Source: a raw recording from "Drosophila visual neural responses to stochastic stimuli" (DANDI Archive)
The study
The authors alter ion channel expression in single cell types of the fruit fly's motion-detection circuit, and ask how the timing of excitatory and inhibitory inputs sets the speed tuning of motion detection. Mi4 is one of the inhibitory medulla inputs to the direction-selective T4 cells.

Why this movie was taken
It is one of many recordings of neurons in the optic lobe of living flies viewing visual stimuli, collected to compare responses in manipulated and control flies. This female carries RNAi against the calcium channel cacophony in Mi4; control flies are in other files. The single panel shows two-photon fluorescence (930 nm excitation) of GCaMP6f in Mi4, brighter when calcium rises. The clip is a 59.69 s excerpt (raw frames 5069-5848 of 11577), with 4 raw frames averaged per movie frame, about 0.31 s apart. Times assume the stated 13 Hz rate; the series header says 3 Hz, taken to be an error. Frames appear already motion-corrected, so black margins and jumps can occur; no bleaching correction was made. Contrast is fixed. Stripes or uniform flicker are probably stray stimulus light. The stimulus during this clip, its times, the scale and the orientation are not recorded. The clip was not chosen for its content and may be uneventful.

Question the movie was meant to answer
Does calcium in these Mi4 neurons change during the visual session, and if so where and with what time course?

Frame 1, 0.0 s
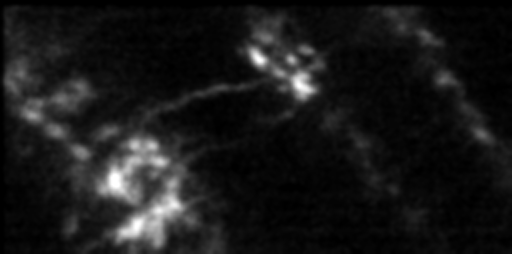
Mi4 is a columnar, GABA-releasing neuron of the fly medulla, with about one per visual column. From other work, it depolarises to light increments with slow, sustained responses, gathers input mainly in the outer medulla layers, and sends a thin neurite to layer M10. There it inhibits T4 dendrites on the trailing side of their receptive field, helping them reject motion in the wrong direction. Cacophony is the pore-forming subunit of a Cav2-type, largely presynaptic calcium channel. Knocking it down should weaken or reshape calcium entry, and so probably the timing of GABA release, though residual channels and other calcium routes may remain.

At this moment Mi4 neurites show resolved GCaMP6f signal in varicose swellings: two dense, bright arbor clusters are joined by thin, dim processes, with fainter beaded rows to either side. The clusters are probably arbors at two medulla levels and the links the connecting neurites, but unrecorded orientation leaves the layers unassigned. In the close-up, the fainter row holds separate swellings, perhaps belonging to neighbouring columns.

Brightness also depends on indicator amount, neurite volume and focus, so brighter arbors need not be more active. This frame sets only a starting level; whether Mi4 is responding, and whether knockdown matters, cannot yet be judged.

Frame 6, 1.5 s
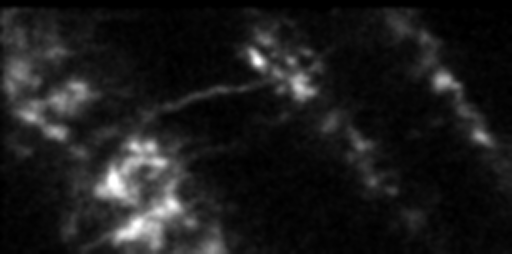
Mi4 arbors in several columns gain signal within about half a second of a change in stray light, so a visual response is likely, with a small shift through focus added. Faint striping across the dark tissue gives way to frame-to-frame flicker at about 0.9 s, probably because the screen starts to change. The left arbor beside the left beaded row rises by about half between 0.6 and 1.2 s. By 1.5 s both rows beyond the upper cluster and a diffuse arbor adjoining the lower cluster have brightened too, by far more than the flicker itself could add. 

Over the same half second the last swelling of the left row, parts of the upper cluster and the lower of the two connecting neurites dim. Neighbouring Mi4 cells view different points in space and have antagonistic surrounds (PMC12672718), so some columns could lose drive as others gain it. A thin neurite fading as separate swellings sharpen fits a small axial shift better. The timing points to the stimulus, but one onset is thin evidence, and no effect of cacophony knockdown can be read.

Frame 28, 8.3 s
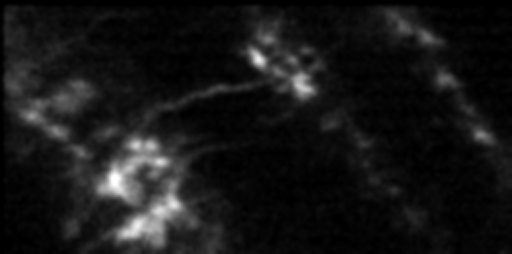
Mi4 arbors in the two beaded rows beyond the upper cluster stay raised while the stray-light flicker lasts and fall when it stops, as expected if the stimulus drives calcium across several columns. Their swellings reach a high level by 2.8 s and hold most of it until about 5.8 s. The flicker ends near 5.9 s, both rows have dropped by 6.5 s, and they finish below their 1.5 s level with their positions and shapes little changed. The arbor adjoining the lower cluster follows the same course at nearly twice its early level, and the left arbor falls a little later. 

This persistence suits Mi4's known sustained ON responses. The upper-cluster swelling nearest the rows does the reverse, halving by about 3 s and recovering by 8.3 s, which an antagonistic surround or a focus shift could produce. Focus remains a contributor, because by 8.3 s the lower connecting neurite and a swelling at the far row's upper end are sharper. The 1.5 s note saw only the onset; the matching offset strengthens a visual origin, although stimulus-evoked movement could share that timing. The main mass of the large lower cluster hardly changes.

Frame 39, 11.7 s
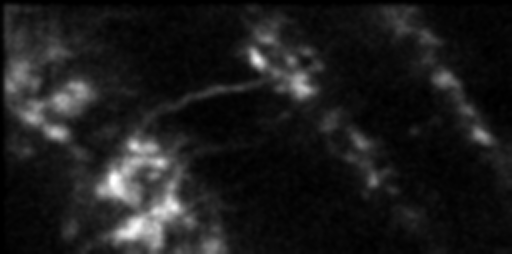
The Mi4 arbor beside the left beaded row gains signal before the stray light changes and keeps gaining after it, so its first climb is probably spontaneous activity or movement and only the later part can be a visual response. The arbor and neighbouring swellings are lowest from about 8.6 to 9.8 s, then climb through 10.5 and 10.8 s. The upper-cluster swelling nearest the rows and the last left-row swelling brighten in the same half second, which suggests tissue shifting through focus as much as calcium. 

Flicker returns at about 11.1 s. The rows beyond the upper cluster, still dim at 11.1 s, start to brighten by 11.4 s, as does the arbor adjoining the lower cluster, and all are higher at 11.7 s. That short delay repeats the onset near 1 s and fits calcium entry driven by the stimulus. The last left-row swelling and the upper-cluster swelling fade again at this step and a faint spot appears between the two rows, so a changed plane adds to the gain.

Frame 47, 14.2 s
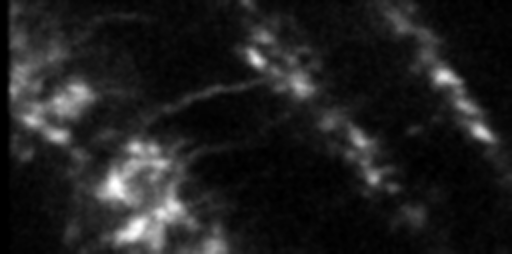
Mi4 arbors on both sides of the field take up signal while the stray-light flicker continues, so a sustained visual response is the likeliest main cause, with some movement through focus. Both rows beyond the upper cluster hold an intermediate level to 12.9 s, about twice the dark level for the nearer row, then step up at 13.2 s. The far row's upper swelling climbs further to 14.2 s. The left arbor rises by about a fifth over the interval, and the arbor adjoining the lower cluster by about a quarter. 

The step at 13.2 s is partly suspect because the faint spot between the rows returns with it as the lower connecting neurite fades, repeating the plane change inferred at 11.7 s. By 14.2 s that neurite has partly recovered, yet the far row remains bright, so focus alone explains the persistence poorly. The bulk of the lower cluster changes little and the upper cluster dims slightly from 12.9 s, so the column holding both clusters does not join its neighbours. A lasting response under lasting stimulation suits Mi4, but no cacophony effect can be read here.

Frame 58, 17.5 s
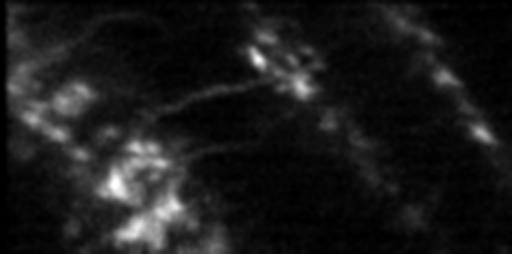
Mi4 swellings in the rows beyond the upper cluster lose signal in two phases, a slow wane in the nearer row during the flicker and a drop in the far row as the flicker stops. The nearer row weakens from about 14.5 s and is almost lost by 17.5 s. The far row's upper swelling holds until 16.0 s, when the flicker ends, and loses about a third by 16.6 s, while its lower swelling stays bright until 16.9 s. Calcium falling as stimulation ends fits the far row's timing and the indicator's speed; the nearer row's earlier wane would need drive that fades or adapts column by column. 

The left arbor and the arbor adjoining the lower cluster stay high to about 16.0 to 16.3 s and then decline, which supports a shared offset. From 16.3 s, however, the last left-row swelling sharpens, the upper-left neurite changes its visible course and the spot between the rows has faded, so the plane changes with the offset. The bulk of the lower cluster changes little, arguing against bleaching.

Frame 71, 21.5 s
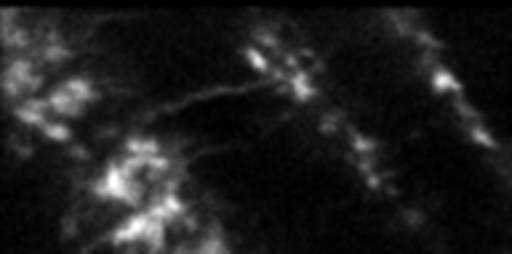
The Mi4 arbors around the left beaded row take up signal just as the stray-light flicker returns, after a slower phase that cannot be stimulus onset. From 18.2 s, with the screen apparently steady, the last left-row swelling fades irregularly and the upper-left neurite weakens, while the nearer row partly returns and the far row's upper swelling brightens by half or more. These gains without flicker fit tissue shifting through focus, or spontaneous calcium in those columns. 

The left arbor sags from 19.7 to 20.9 s, then jumps at 21.2 s, the frame in which flicker begins, and is higher still at 21.5 s together with its upper neighbours and the second left-row swelling. The nearer row and the arbor adjoining the lower cluster step up with them, while the far row's lower swelling dims and both large clusters hold nearly steady. Drive arriving in selected columns would explain this third matched onset, though a faint process sharpening beside the left arbor keeps focus a contributor.

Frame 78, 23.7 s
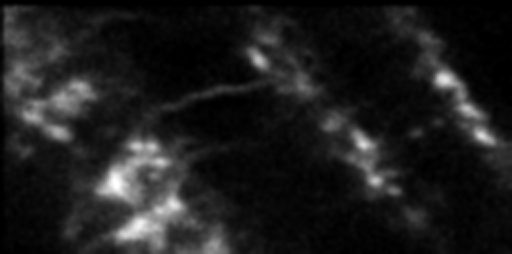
Mi4 swellings in the two rows beyond the upper cluster brighten further about a second into the flicker, most likely from stimulus-driven calcium together with tissue movement. By 22.2 s both rows step up, a middle swelling stands out in the far row and the spot between the rows returns, while the upper-cluster swelling nearest the rows dims. Antagonistic drive to different columns could produce opposite signs, but the spot's return suggests that the plane shifts as well. 

The new arrangement then largely holds. By 23.4 to 23.7 s the far row's upper swelling is about a fifth weaker and the nearer row fluctuates, while the middle swelling stays visible, so any loss of calcium is modest and local. The left arbor keeps most of its 21.5 s gain, staying about a third above its level before the flicker, and the arbor adjoining the lower cluster stays high too. That plateau is what Mi4's sustained response should look like under continued stimulation. The bulk of the lower cluster stays steady.

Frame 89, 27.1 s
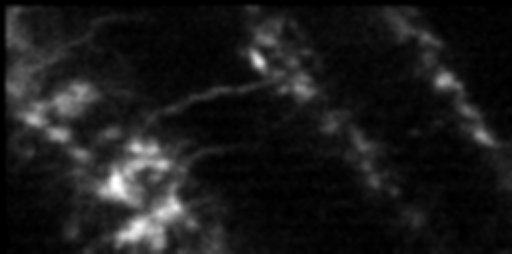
Mi4 swellings in both rows beyond the upper cluster hold a high signal while the flicker lasts and lose it when the flicker stops, so falling calcium is likely, with the plane changing at the same moment. After peaking near 24.0 to 24.3 s, the nearer row wanes over a second or so and partly recovers by 26.2 s, while the far row stays bright. Some columns may be losing drive, though the spot between the rows weakens and returns in a similar way, so gentle focus drift could contribute. 

The flicker ends at about 26.3 s. Between 26.2 and 27.1 s both rows fall by roughly 40 to 50 percent and the arbor adjoining the lower cluster by a similar amount, the delay seen at the two earlier offsets. The last left-row swelling and the one beside the lower cluster reappear in that step, the upper-left neurite sharpens and the upper-cluster swelling nearest the rows brightens, so part of the loss is still movement. The left arbor has hardly fallen yet. The bulk of the lower cluster remains steady, so the response is not field-wide.

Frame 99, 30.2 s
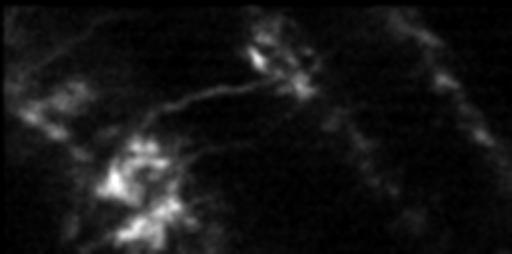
Mi4 arbors on both sides of the field lose signal while the stray light stays free of flicker, as expected if calcium drains from several columns after stimulation. The left arbor and the swelling beside the lower cluster fade from 27.1 to 28.0 s, and the arbor ends dimmer still at 30.2 s. The arbor adjoining the lower cluster sinks with them. The nearer row beyond the upper cluster wanes to a faint trace by about 29.5 s, and the far row falls by nearly half with its swellings still in place. 

The last left-row swelling now fades together with these rows instead of opposing them, so simple reversal between the same two planes does not fit, whereas waning drive does. The later part is slower than GCaMP6f decay, so some calcium may linger or focus may drift. A focus contribution is supported by the upper connecting neurite being sharper by 30.2 s, and by the lower one being traceable farther toward the upper cluster as its near part fades. Both large clusters hold nearly steady, arguing against bleaching or a field-wide calcium fall.

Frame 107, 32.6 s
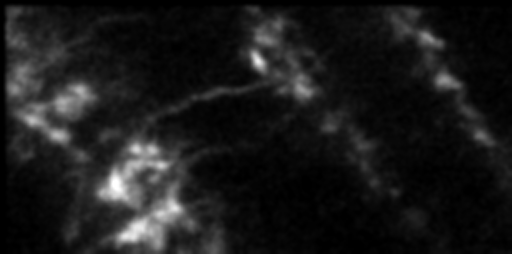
Mi4 arbors around the left beaded row gain signal as flicker returns, probably a local visual response, while the two rows beyond the upper cluster follow about a second later. The left arbor is lowest near 30.2 to 30.5 s and edges up by 31.1 s. It then climbs steeply at 31.4 s, as the flicker begins, and from 31.7 s stays some 60 percent above its low with the first two row swellings. That climb and plateau suit Mi4's known sustained responses. Diffuse signal beyond the arbor grows too, and the arbor adjoining the lower cluster rises modestly. 

The upper-left neurite's altered course by 31.4 s and a brief brightening of the upper cluster at 31.7 s show that focus also shifts. From 32.3 s both rows begin to brighten as the last left-row swelling and the one beside the lower cluster fade, the familiar plane-change pattern. Different delays in different columns could reflect where the stimulus falls in their receptive fields. The bulk of the lower cluster stays steady, so any calcium gain is local, with no cacophony effect established.

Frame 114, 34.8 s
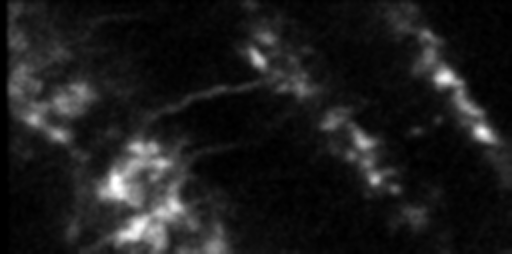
Mi4 swellings in the two rows beyond the upper cluster brighten in two steps while the flicker continues, so stimulus-driven calcium probably builds up as tissue moves back and forth through focus. Both rows rise from 32.6 to 33.2 s, sag at 34.2 s and rise again to their highest level at 34.8 s, about three and a half seconds after the flicker began. The arbor adjoining the lower cluster also climbs by about half. The spots between the rows, now a pair and perhaps parts of a thin crossing neurite, appear, weaken and return in step with the rows. 

Meanwhile the upper-cluster swelling nearest the rows and the far part of the lower connecting neurite do the opposite, fading, partly recovering at 34.2 s and fading again. Activity in separate columns could produce opposite signs, but would not readily make all these structures reverse together, so the two-step shape is best put down to movement. The left arbor sinks from 32.9 s but stays well above its level before the flicker, so sustained calcium is still possible there. The main mass of the lower cluster stays steady.

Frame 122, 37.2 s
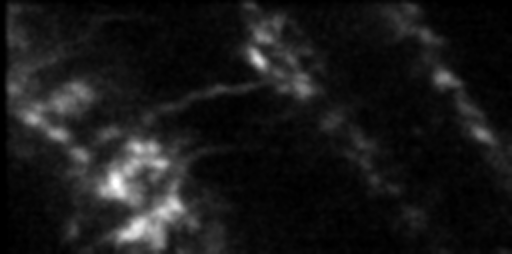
Mi4 swellings in both rows beyond the upper cluster lose signal as the stray-light flicker stops, so calcium probably falls with the end of stimulation while the tissue also moves through focus. The nearer row weakens slightly after 34.8 s and the far row stays bright until 36.3 s. The flicker ends at about 36.6 s, and both rows drop by 36.9 s and further by 37.2 s, to about half. The arbor adjoining the lower cluster also declines, although it begins before the end. 

With the drop, the last left-row swelling and the one beside the lower cluster return, the upper cluster sharpens and the upper-left neurite changes course, which calcium alone would not readily produce. Similar drops came near 6, 16.3 and 26.5 s, each within a second of the flicker's end, so the roughly ten-second rhythm follows the alternation of stray light rather than a free-running rhythm in the fly. Stimulus-evoked movement could share this timing, so the two contributions are not separated. The left arbor has only begun to fall and most of the lower cluster holds steady.

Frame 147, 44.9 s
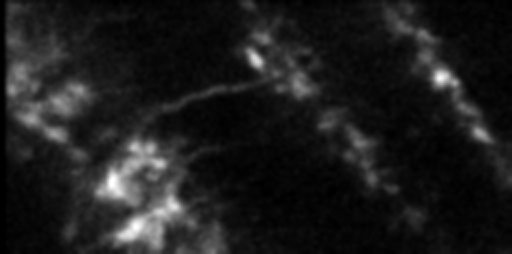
Mi4 arbors around the left beaded row lose signal in the steady period and regain it with the next flicker, which makes a repeated visual response likely. The left arbor dims by 38.5 s while the last left-row swelling and the one beside the lower cluster persist, so lost focus alone explains it poorly. It stays low until the flicker resumes at about 41.6 s. It then climbs over some 1.5 s with diffuse signal beyond it, and largely holds through 44.9 s, as sustained Mi4 drive would. 

Both rows beyond the upper cluster and the arbor adjoining the lower cluster sink and recover on the same schedule, although the rows sag again near 43.4 s before rising. The upper cluster sharpens as the rows fade and dims as they return, which suggests a plane change, opposed drive to different columns, or both. The left arbor's rises near 11, 21.2, 31.4 and now 41.8 s each fall close to the start of a flicker period, so the external light sets their pace, though the one near 11 s began early. The bulk of the lower cluster barely changes, and no cacophony effect can be read.

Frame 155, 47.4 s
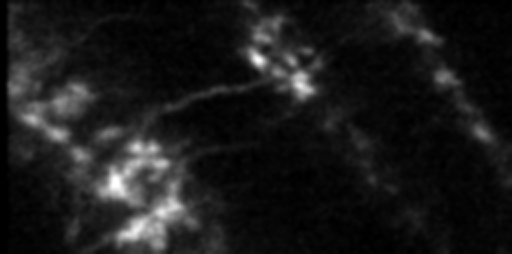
Mi4 swellings in the two rows beyond the upper cluster lose signal as the flicker stops, probably because calcium falls while the tissue also moves through focus. Both rows dip to a low at 45.5 s and recover to a high at 46.2 s. The flicker ends at about 46.5 s, and the rows fall sharply by 47.1 s and stay low, the nearer row almost vanishing. The arbor adjoining the lower cluster drops by over a third in the same half second. 

The brief dip at 45.5 s came with the flicker still on. The upper-cluster swelling nearest the rows and the last left-row swelling do the reverse there and at each later turn, and the lower connecting neurite can be followed almost to the upper cluster at 47.1 s. Movement explains that dip best and must add to the final drop. The drop follows those near 6, 16.3, 26.5 and 36.9 s, all within a second of a flicker's end, which a spontaneous rhythm would not readily match. The left arbor loses some signal by 47.1 s while neighbouring left-row swellings stay sharp, so calcium may fall there too. The bulk of the lower cluster holds steady.

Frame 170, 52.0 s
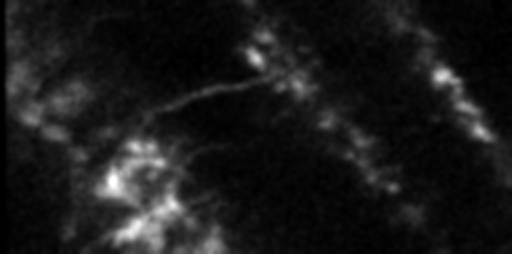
Mi4 arbors in the upper cluster and around the left beaded row lose signal slowly during the steady period, and the two rows beyond the upper cluster then brighten as soon as flicker returns. The upper cluster is brightest at 48.0 s, and its swelling nearest the rows loses about 40 percent by 51.1 s with its main form in place; the left arbor and its row dim too. The far row gains briefly at 48.9 s, but both rows then weaken alongside the upper cluster instead of opposing it. The upper cluster can therefore change strongly without the rows brightening, so the two are not simply exchanged by one plane change. Slow loss of calcium or gradual defocus could cause the fade. 

Flicker begins at about 51.7 s, and by 52.0 s both rows and the arbor adjoining the lower cluster have nearly doubled, while the left arbor has only started to rise and the upper-cluster swelling is little changed. Rises near 2, 12, 22, 33 and 42 s likewise followed flicker onsets, so a visual response is the likeliest source, with stimulus-evoked movement the main rival. The lower cluster's main mass falls little. No cacophony effect can be assigned.

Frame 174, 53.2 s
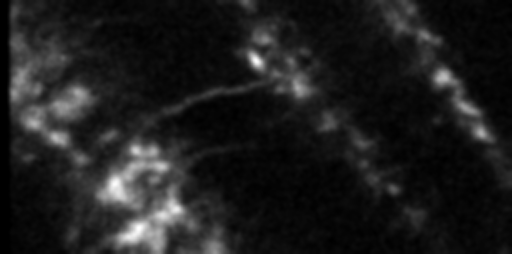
Mi4 arbors around the left beaded row gain signal over the first second and a half of the flicker, probably a local visual response, with a focus change added at the end. The left arbor and the first row swellings brighten from 52.3 s and keep climbing to 53.2 s, while the nearer row and the far row's upper swelling hold or slip slightly and the arbor adjoining the lower cluster stays high. These columns therefore rise more slowly than the rows, which jumped at once. GCaMP6f can rise faster than this, so the climb suits Mi4's known slow responses. The swellings also sharpen early, however, so gradual refocusing could contribute. 

At 53.2 s the small swelling beside the lower cluster and a spot below the left row become distinct, the upper cluster sharpens and the far row's upper stretch brightens as the nearer row weakens. That mixture points to a changed plane. The lower cluster's brightest swelling softens slightly, so there is no field-wide gain. The arbor's rise again follows a flicker onset, as it did near 21, 31 and 42 s.

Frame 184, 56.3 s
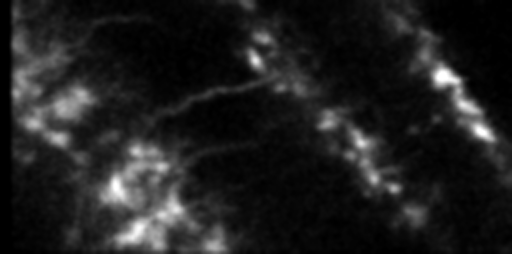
Mi4 swellings in the two rows beyond the upper cluster gain signal over about two to three seconds late in the flicker, probably from continuing visual drive on top of another focus shift. Both rows are still modest at 53.8 s. The far row's upper swelling then climbs to a high level by about 55.4 s and edges up afterwards, while the nearer row keeps rising to 56.3 s; both reach their brightest levels near the end of this flicker period. The arbor adjoining the lower cluster rises too. The paired spots between the rows return by 54.2 s and the upper-cluster swelling nearest them fades, so movement contributes. The rows keep brightening in unchanged shapes, which slow drive to several columns would explain, although gradual refocusing could do the same. 

The upper-left neurite now sharpens as the rows rise, whereas it previously tended to sharpen as they fell, so I described the recurring plane change as too simple a two-state switch. The left arbor largely holds its gain from 53 s under continuing stimulation, supporting sustained calcium there. The main mass of the lower cluster stays nearly steady, so any response is local, and no cacophony effect can be read.

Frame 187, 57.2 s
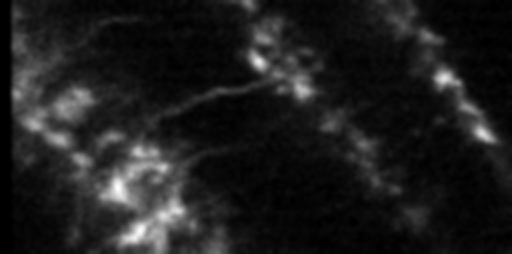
Mi4 swellings in the two rows beyond the upper cluster lose signal as the flicker ends, so calcium probably falls with the stimulus while the tissue again moves through focus. Both rows dim only slightly by 56.6 s, when the flicker stops, then drop by 56.9 s and further by 57.2 s, the nearer row losing most. The arbor adjoining the lower cluster falls by about a third over the same half second. As they drop, the upper-cluster swelling nearest them, the last left-row swelling and the one beside the lower cluster all return, and a separate swelling sharpens higher in the far row. Waning drive could dim the rows but would not readily restore so many other structures at once. 

This sixth drop, after those near 6, 16.3, 26.5, 36.9 and 47.1 s, again comes within about half a second of the flicker's end, and GCaMP6f can decay this quickly. Ending with the stimulus is what the calcium rise I favoured at 56.3 s should do, although movement at the same moment keeps it from being proof. The left arbor falls only slightly while diffuse signal above it fades, and most of the lower cluster is steady, so no field-wide calcium fall is evident.

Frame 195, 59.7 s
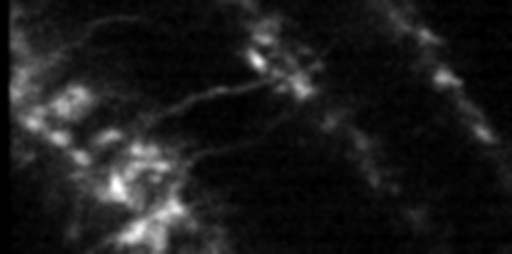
Mi4 arbors around the left beaded row lose signal and regain it here without any flicker in the stray light, so this rise is probably spontaneous activity or movement, not a response to stimulus onset. The arbor and first two row swellings dim from 57.5 to 58.5 s, then climb past their starting level by 59.4 s and stay raised at 59.7 s. Their shapes change little and the last row swelling stays in view throughout, so local calcium is possible. The last row swelling and the small swelling beside the lower cluster rise too, however, and finer detail in the arbor at 59.7 s suggests some refocusing. 

Meanwhile both rows beyond the upper cluster and the arbor adjoining the lower cluster stay low or keep fading, as they did after earlier flicker periods, while the lower connecting neurite becomes traceable to the upper cluster. The bulk of the lower cluster barely changes. The left arbor therefore carries changes of its own on top of those paced by the light. Overall, calcium changes tied to the stimulus are likely in several columns, but movement obscures their size, and no cacophony effect can be established.

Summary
Mi4 is a columnar, GABA-releasing medulla neuron (PMC5435463). From other work, it responds slowly and sustainedly to light increments and inhibits T4 dendrites on their null side, helping them reject the wrong direction of motion (PMC7069908). Cacophony knockdown should reduce presynaptic calcium entry, and so probably alter GABA release.

Here Mi4 arbors kept their layout for a minute while stray light alternated between about five seconds of flicker and five without, starting near 0.9, 11.1, 21.2, 31.4, 41.6 and 51.7 s. The two rows beyond the upper cluster, the arbor adjoining the lower cluster and the left arbor were brighter in all six flicker periods. The upper-cluster swelling nearest the rows was dimmer in all six, and the bulk of the lower cluster stayed within a few percent. Stimulus-driven calcium in some columns is the likeliest reading, with tissue movement added, because thin neurites and small swellings often came or went at the same turns.

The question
The movie answers mostly yes, with movement as the caution. During flicker the nearer row reached 2.2 to 2.8 times its level before, the arbor adjoining the lower cluster 1.6 to 2.3 times and the left arbor 1.4 to 1.9 times. The rows usually started within a second, sometimes later, and lost half their gain within about 0.6 s of the flicker's end. Flicker probably marks the stimulus, but its content is unknown, and stimulus-evoked movement would share its timing. The upper cluster faded strongly from 48 to 51 s without the rows rising, so one plane change does not explain everything. Two control clips and three other knockdown clips show the same alternation of stray light. Their bright arbors rise or fall by ten percent or less, with mixed signs in both groups, so no cacophony effect can be read.

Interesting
1. The rows' ten-second rhythm follows the stray light, not a free-running rhythm of the fly. I am confident of the locking and moderately confident that calcium contributes. Aligning traces to stimulus logs and adding a calcium-insensitive red marker would separate calcium from movement.

2. Some changes ignore the flicker: the left arbor began to climb before 11 s and rose again at 59 s, and the far row's upper swelling brightened from 18 to 20 s. These may be spontaneous activity or focus drift. Confidence is low. Imaging a volume in darkness would test this.

3. The column holding both clusters does not brighten with its neighbours: the lower cluster is steady and part of the upper cluster dims. An antagonistic surround, known for Mi4 (PMC12672718), could suppress it, or it may hold much indicator and shift in focus. I am confident of the pattern, not its cause. Mapping receptive fields and presenting spots of different sizes would help.

